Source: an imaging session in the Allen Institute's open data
# A motor cortex neuron that earned water with little need to learn

For fourteen minutes, one neuron near the surface of a mouse's motor cortex controlled a water port. When the cell fired, the port slid toward the mouth, and the mouse drank on 66 of 81 trials. That looks like mastery of a brain-computer interface. Yet the neuron would have succeeded as often had the trials been scheduled at random. It did tend to burst three to four seconds after each reward, about when the next trial was due, but its longest bursts held up that trial for as long as half a minute.

The neurons around it, meanwhile, followed the task closely. Some reported the port's movement within tens of milliseconds, more than a third joined a wave of activity as it reached the mouth, and others fell quiet during drinking. The session shows a circuit that tracks a task well while the one cell that determines reward is active enough to succeed without clearly changing.

## The circuit and the task

The upper layers of motor cortex combine sensory and other long-range input with local recurrent activity, and pass the result to the deeper cells that influence movement. Tying reward to a single "conditioned" neuron asks whether this network can find one of its own members and drive it on demand. In published work with this task, mice typically did so within tens of trials: the conditioned neuron's response roughly doubled by trial 40, while most neighbours changed little (Daie et al., 2026, bioRxiv preprint).

Here, a head-fixed adult female mouse was imaged in primary motor cortex at a nominal depth of 100 µm, around the top of layer 2/3, at 58 frames per second. She carried a virally delivered calcium indicator, jGCaMP8s, concentrated in cell bodies. Neurons of the VGLUT2 lineage also carried a transgenic indicator and a light-gated channel, which the task did not use. The virus does not distinguish excitatory from inhibitory neurons, so cell types are unknown. The field held 386 clearly active neurons. Activity is given as a percentage of each cell's resting fluorescence, an indirect and slowed measure of firing.

Each trial began with the port withdrawing, followed by a tone. Fluorescence above a threshold in the conditioned neuron then stepped the port forward, with a delay of about half a second. Thirteen steps within ten seconds brought it to the mouth, where a lick released water. After a reward, the next trial could not begin until the neuron had gone quiet, and then followed about two seconds later. The mouse's training history is not recorded, but she knew the port: her first rewarded lick came a median of 76 ms after it arrived.

## The conditioned neuron is an outlier in a sparse population

Most neurons in this field were silent most of the time. Counting only clear calcium events, the median cell produced 2.2 per minute and spent 4% of the session in one. A typical event lasted a second and roughly doubled the cell's fluorescence. At any moment about 6.5% of the cells were active, and the busiest tenth supplied 46% of all event activity. Because cells without a clear signal are left out, the tissue as a whole is probably sparser still.

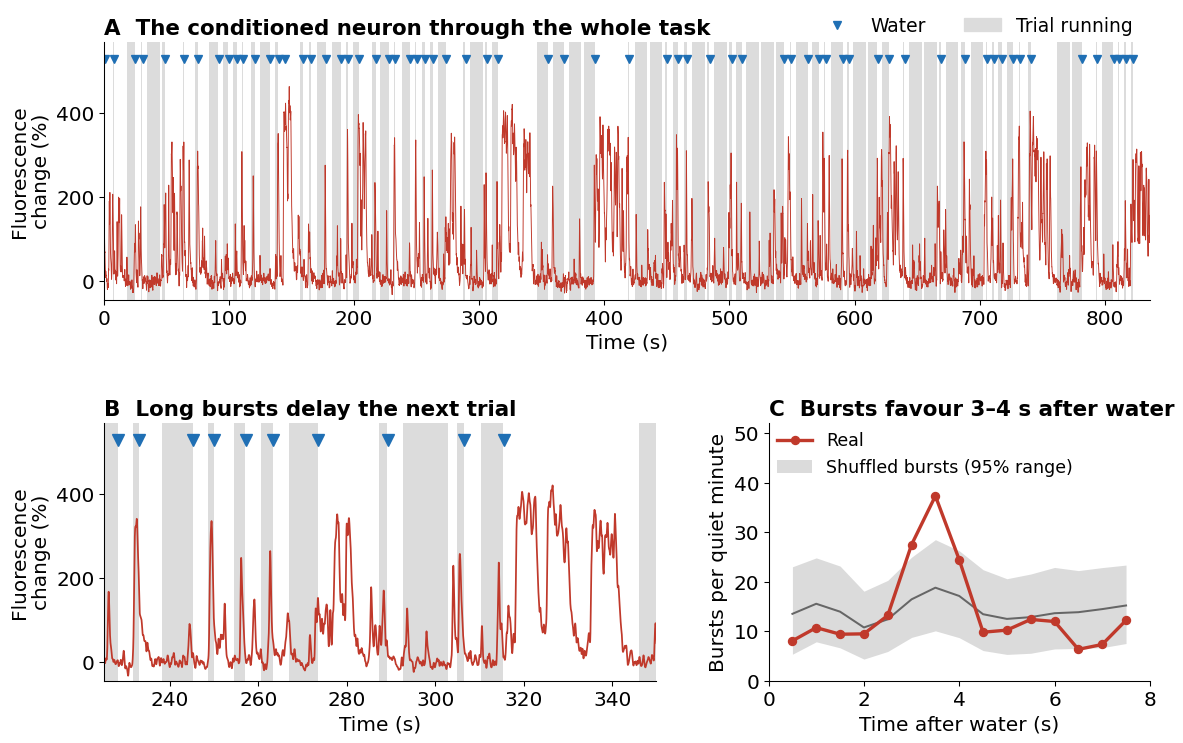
The conditioned neuron sat at the far end of this distribution. It was active 44% of the time, third among the 386, and its summed signal was roughly 20 times that of the median cell. It produced 139 large bursts, meaning episodes in which its fluorescence at least doubled, with a median duration of 1.2 s and a median peak of about 210%. Eleven of these were plateaus lasting 5 to 16 s, and they carried half of its burst signal. Only ten other neurons ever sustained an event beyond ten seconds.

The bursts belonged to the cell itself. They were unrelated to the glow of the surrounding neuropil, the mesh of axons and dendrites between cell bodies, and to motion of the brain (correlations of 0.02 and −0.02). Nor did that day's conditioning create the plateaus, since a 12-second episode occurred during rest before any trial had been run. The cell probably has a low threshold or a strong sustained input. Unusually active cells are deliberately chosen for this task (Daie et al., 2026), so it is not a random sample of its neighbours.

## It tends to burst a few seconds after the water

Two-thirds of the neuron's signal (67%) fell between a reward and the next trial, periods that made up 47% of the session. The plateaus spent 93% of their duration there. The pause after a reward normally lasted 3.7 s, but on ten occasions the neuron stretched it beyond ten seconds, and once to 30 s.

It is tempting to call this a reward response, but the rules of the task are enough to produce it. Any long burst that begins in a trial delivers the port within a second or two, and the rest of it then counts as following the reward. When the same rules were applied to the neuron's activity played backward, 68% of the signal again fell after the simulated rewards.

A fairer comparison asks how readily a burst starts while the cell is quiet. During trials it started 12 bursts per quiet minute, and between trials, once drinking was over, it started 20. Part of the difference reflects bursts arriving in clusters, since the same bursts in shuffled order give 12 and 15. A running trial, at any rate, did not make the neuron more likely to fire.

One moment did stand out (panel C above). Between three and four seconds after water, the cell started 37 bursts per quiet minute, three times its rate at other times and twice the 19 expected from shuffled bursts (p = 0.001). Of these 24 bursts, 17 began before the port had withdrawn, so they were not simply responses to a new trial. They came at a useful time, because 41% of trials opened with a burst already under way, against 28% by chance. Such trials were often over quickly: of 27 completed in under two seconds, 22 began this way.

The cell may be rebounding after drinking, since many of its neighbours recover from suppression at about this time. It could also be anticipating the next trial. In the published experiments, changes in connectivity were concentrated in neurons active just before a trial (Daie et al., 2026). This session cannot separate the two explanations.

## Success required no learning

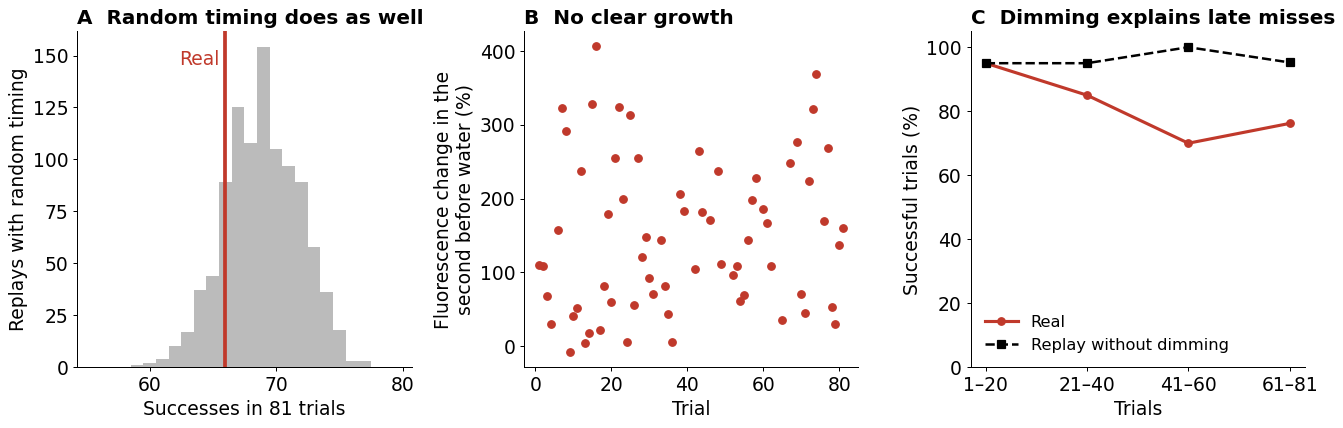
Replaying the neuron's fluorescence through a model of the port reproduces the real successes and misses. Starting each replayed trial at a random nearby moment gives 69 successes, with 95% of replays between 63 and 74. The real count was 66. Even the minute of rest just before the task would have brought the port home in 77% of ten-second windows.

The interface was also generous, because its threshold lay at about the cell's resting fluorescence. In the first 20 trials, noise and small fluctuations moved the port at 11 steps per ten seconds while the cell was near rest, close to the 13 required. Most successes still involved a burst, but the burst often had only to finish the job.

The cell's activity did not clearly grow. Its signal in the second before reward was unrelated to trial number (rank correlation 0.14, p = 0.28, and 0.05 over the first 40 trials). Its burst rate during trials was 12.2 per quiet minute in the first half and 12.5 in the second. There is one hint in the other direction. Its rate three to four seconds after water rose from 25 to 57 bursts per quiet minute, which could be emerging anticipation but could also be chance (p = 0.06).

Performance, if anything, slipped, from 36 of the first 40 trials to 30 of the last 41 (p = 0.08), and optics can account for this. The resting signal read by the interface dimmed by 20% and sank below the threshold, so the port's unearned creep fell to under three steps per ten seconds. With the dimming removed, the replay succeeds on 40 of those last 41 trials. The experimenter also made the task somewhat harder near trial 21 and easier twice near the end.

A plausible reason for the lack of clear learning is that there was little to gain. The mouse succeeded on 19 of the first 20 trials, and more activity would have lengthened the pauses as well as shortening the trials. Longer pauses also accompanied rising activity in the published experiments (Daie et al., 2026). This session is short, however, and cannot exclude a small change or one that would have come later.

## Its bursts have company in and out of a trial

Over the session as a whole, the conditioned neuron did not follow the crowd. Its correlation with the average of the other cells was −0.01, against 0.11 for the median neuron. It was not isolated, though. Thirty-six cells reliably rose with it and 37 fell, with the strongest partner reaching a correlation of 0.37. The partners were scattered across the field, with no preference for its neighbourhood. Together the other cells predicted 34% of its variance in held-out stretches of the recording, against less than 1% by chance. It probably shares input with a small, dispersed set of neurons.

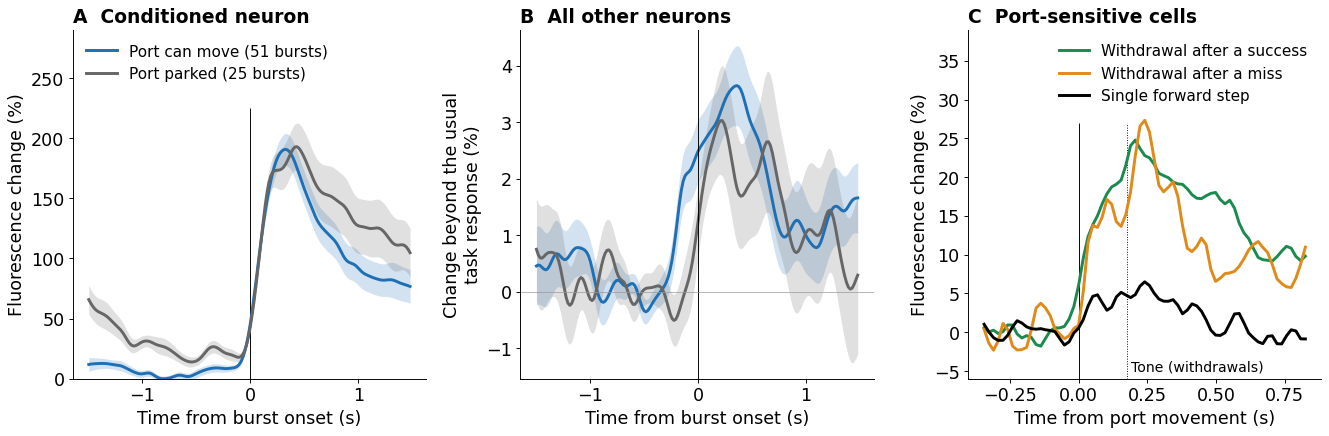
The task provides a natural comparison, because bursts move the port during a trial and do nothing between trials (panels A and B). A burst within a trial is often followed by the port's arrival, which excites many cells in its own right. With the usual responses to reward and to the start of a trial set aside, the two situations looked much alike. In the half second after a burst began, the other neurons rose by an average of 3.1% within trials and by 2.3% with the port parked (p = 0.01 for the latter). By about a second, the rise had faded to 1.5% and 1.3%. The start of a burst therefore coincides with a brief, small rise in the network even when nothing is at stake. Shared input is a likelier cause than the influence of one cell.

What differed was the order of events. Within trials, the population had already risen by 1.5% in the quarter second before the burst, and the brain, which shifts slightly when the mouse moves, gave a small twitch at about the same time. Neither happened between trials. Some bursts within trials may thus ride on a broader command that accompanies a movement, which hints at an active contribution by the mouse. If it was a strategy it was a poor one, because a twitch was followed by a burst only 15% of the time, against 11% for any quiet moment in a trial.

## A small group reports the port's movement at once

When the port withdrew to start a trial, 46 neurons (12%) responded within a third of a second, rising by about 20% (panel C above). The rest of the population changed by 1%. The group's response began within roughly 50 ms of the port's departure, a figure uncertain by about as much again. It preceded both the tone, which came 180 ms after the withdrawal, and the mouse's own reaction, which displaced the brain about 85 ms after the cells had begun to rise. Half of the cells were individually detectable before the tone, which may have added to the later peak. The group's response appeared on more than nine in ten trials and did not fade over the session.

These cells responded whether the previous trial had been a success or a miss. They also registered single forward steps of the port, with a rise of about 4% across 71 isolated steps, although hardly any one cell did so reliably. Information about the conditioned neuron's effect on the world therefore returned to its own patch of cortex, as a weak signal spread over several dozen cells. No neuron responded reliably when the ten seconds expired, but there were only 15 misses and no cue marked that moment.

The speed suggests a sensory input. In the published apparatus a pole on the port provides feedback through the whiskers (Daie et al., 2026), and the whisker region of motor cortex is densely innervated by somatosensory cortex (Sreenivasan et al., 2016, Neuron). Touch is a reasonable guess here, but the sound or vibration of the motor would fit equally well.

## The largest shared event surrounds the first lick

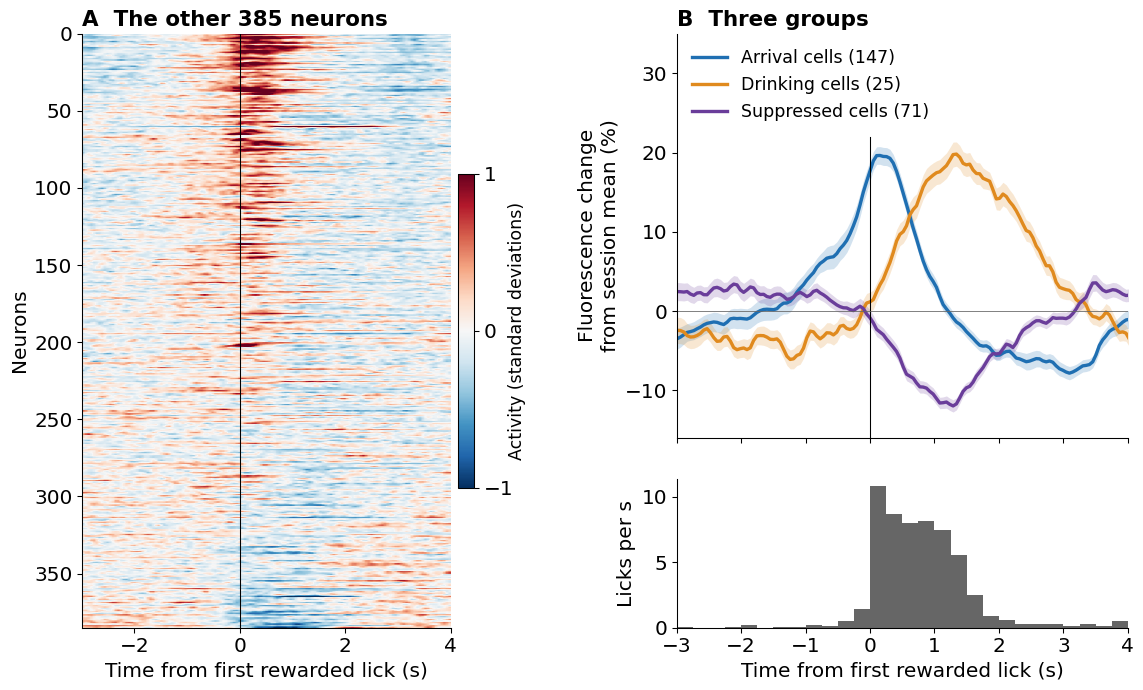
As the port arrived, 147 of the other 385 neurons (38%) rose above their usual level. The wave reached half height 0.3 s before the first rewarded lick, peaked 0.1 s after it and was back to half by 0.7 s. At one second no more than a quarter remained, although the mouse was still licking seven times per second. Since calcium outlasts spikes, the firing must have been briefer still. These cells marked the start of a licking bout much more than its continuation. A neuron's response at arrival said almost nothing about its response to withdrawal (correlation 0.09).

The wave was dependable on average and sparse on any one trial. Of cells identified on half of the rewards, 95% also rose on the other half. Yet the typical arrival cell produced a distinct event on only 21% of rewards, against 12% of random intervals, and the active share of the whole population rose only from about 6% to 10%. A core of about two dozen cells produced an event on most rewards. The rest joined intermittently, or too weakly to be seen on single trials.

Water was not necessary. On four occasions the mouse managed to touch the port while it was still one or two steps short, and received nothing. The arrival cells rose just as high as on rewarded trials, in a similar pattern across cells (correlation 0.73). Licking alone was not sufficient, however. In 31 further unrewarded bouts, at a port already parked by the mouth, they rose by about half as much, from a low starting point and barely past their session average. One guess is that the wave reflects an effortful reach with the tongue and the posture that goes with it, which would agree with the strong movement signals found in motor regions of the mouse brain (Wang et al., 2025, Nature Neuroscience). The feel of the approaching port or the expectation of water could also contribute.

The brain moved most at just this moment, so some of the signal could be optical. Discounting everything that follows brain displacement leaves 87 excited cells, a rough figure that also discards true movement-related firing. A stricter correction for neuropil leaves 139.

## Drinking suppresses nearly a fifth of the cells

As the wave receded, a different pattern took over. Twenty-five neurons (6%) were active late in the bout, peaking 1.3 s after the first lick, and only seven of them were also arrival cells. A larger group of 71 neurons (18%) dropped below the level they held when the mouse was still and not licking, by an average of 15% of resting fluorescence. Virtually all suppressed cells identified on half of the rewards also fell on the other half. The brain had returned to its resting position by then, and the count stayed between 68 and 84 however the neuropil was treated.

The suppression was deepest near the end of the bout, which lasted about 1.5 s, and eased over the next two seconds. Thirty-two neurons rose when licking stopped, but about two-thirds of them belonged to the suppressed group and only seven climbed above their session average. What looks like a response to the end of drinking is mostly release from suppression.

The suppressed group included 21 of the 46 port-sensitive cells, so part of the population that monitors the port is turned down once the water has been secured. Local inhibition recruited by the arrival wave could do this. So could a loss of excitatory input as the mouse stops exploring and settles into rhythmic licking. Calcium imaging of unidentified cells cannot separate the two.

## What this session adds

These results come from one neuron, one field and one mouse, without measurements of limb movement, whisking or pupil size. Within those limits, the circuit had much of what learning would seem to need: rapid feedback about the port, a clear signal at the moment of arrival, and a conditioned neuron whose activity was shared with a set of partners and loosely tied to the cycle of trials. What it may have lacked was a reason to change. In the deep layers of rat motor cortex, neurons weakly coupled to the population are the ones most closely tied to body movements (Kells et al., 2019, Nature Communications), so one guess is that this cell's long bursts serve some posture or movement that went unobserved. Whatever its usual job, its frequent bursts and a forgiving threshold were enough to win water on four trials in five.

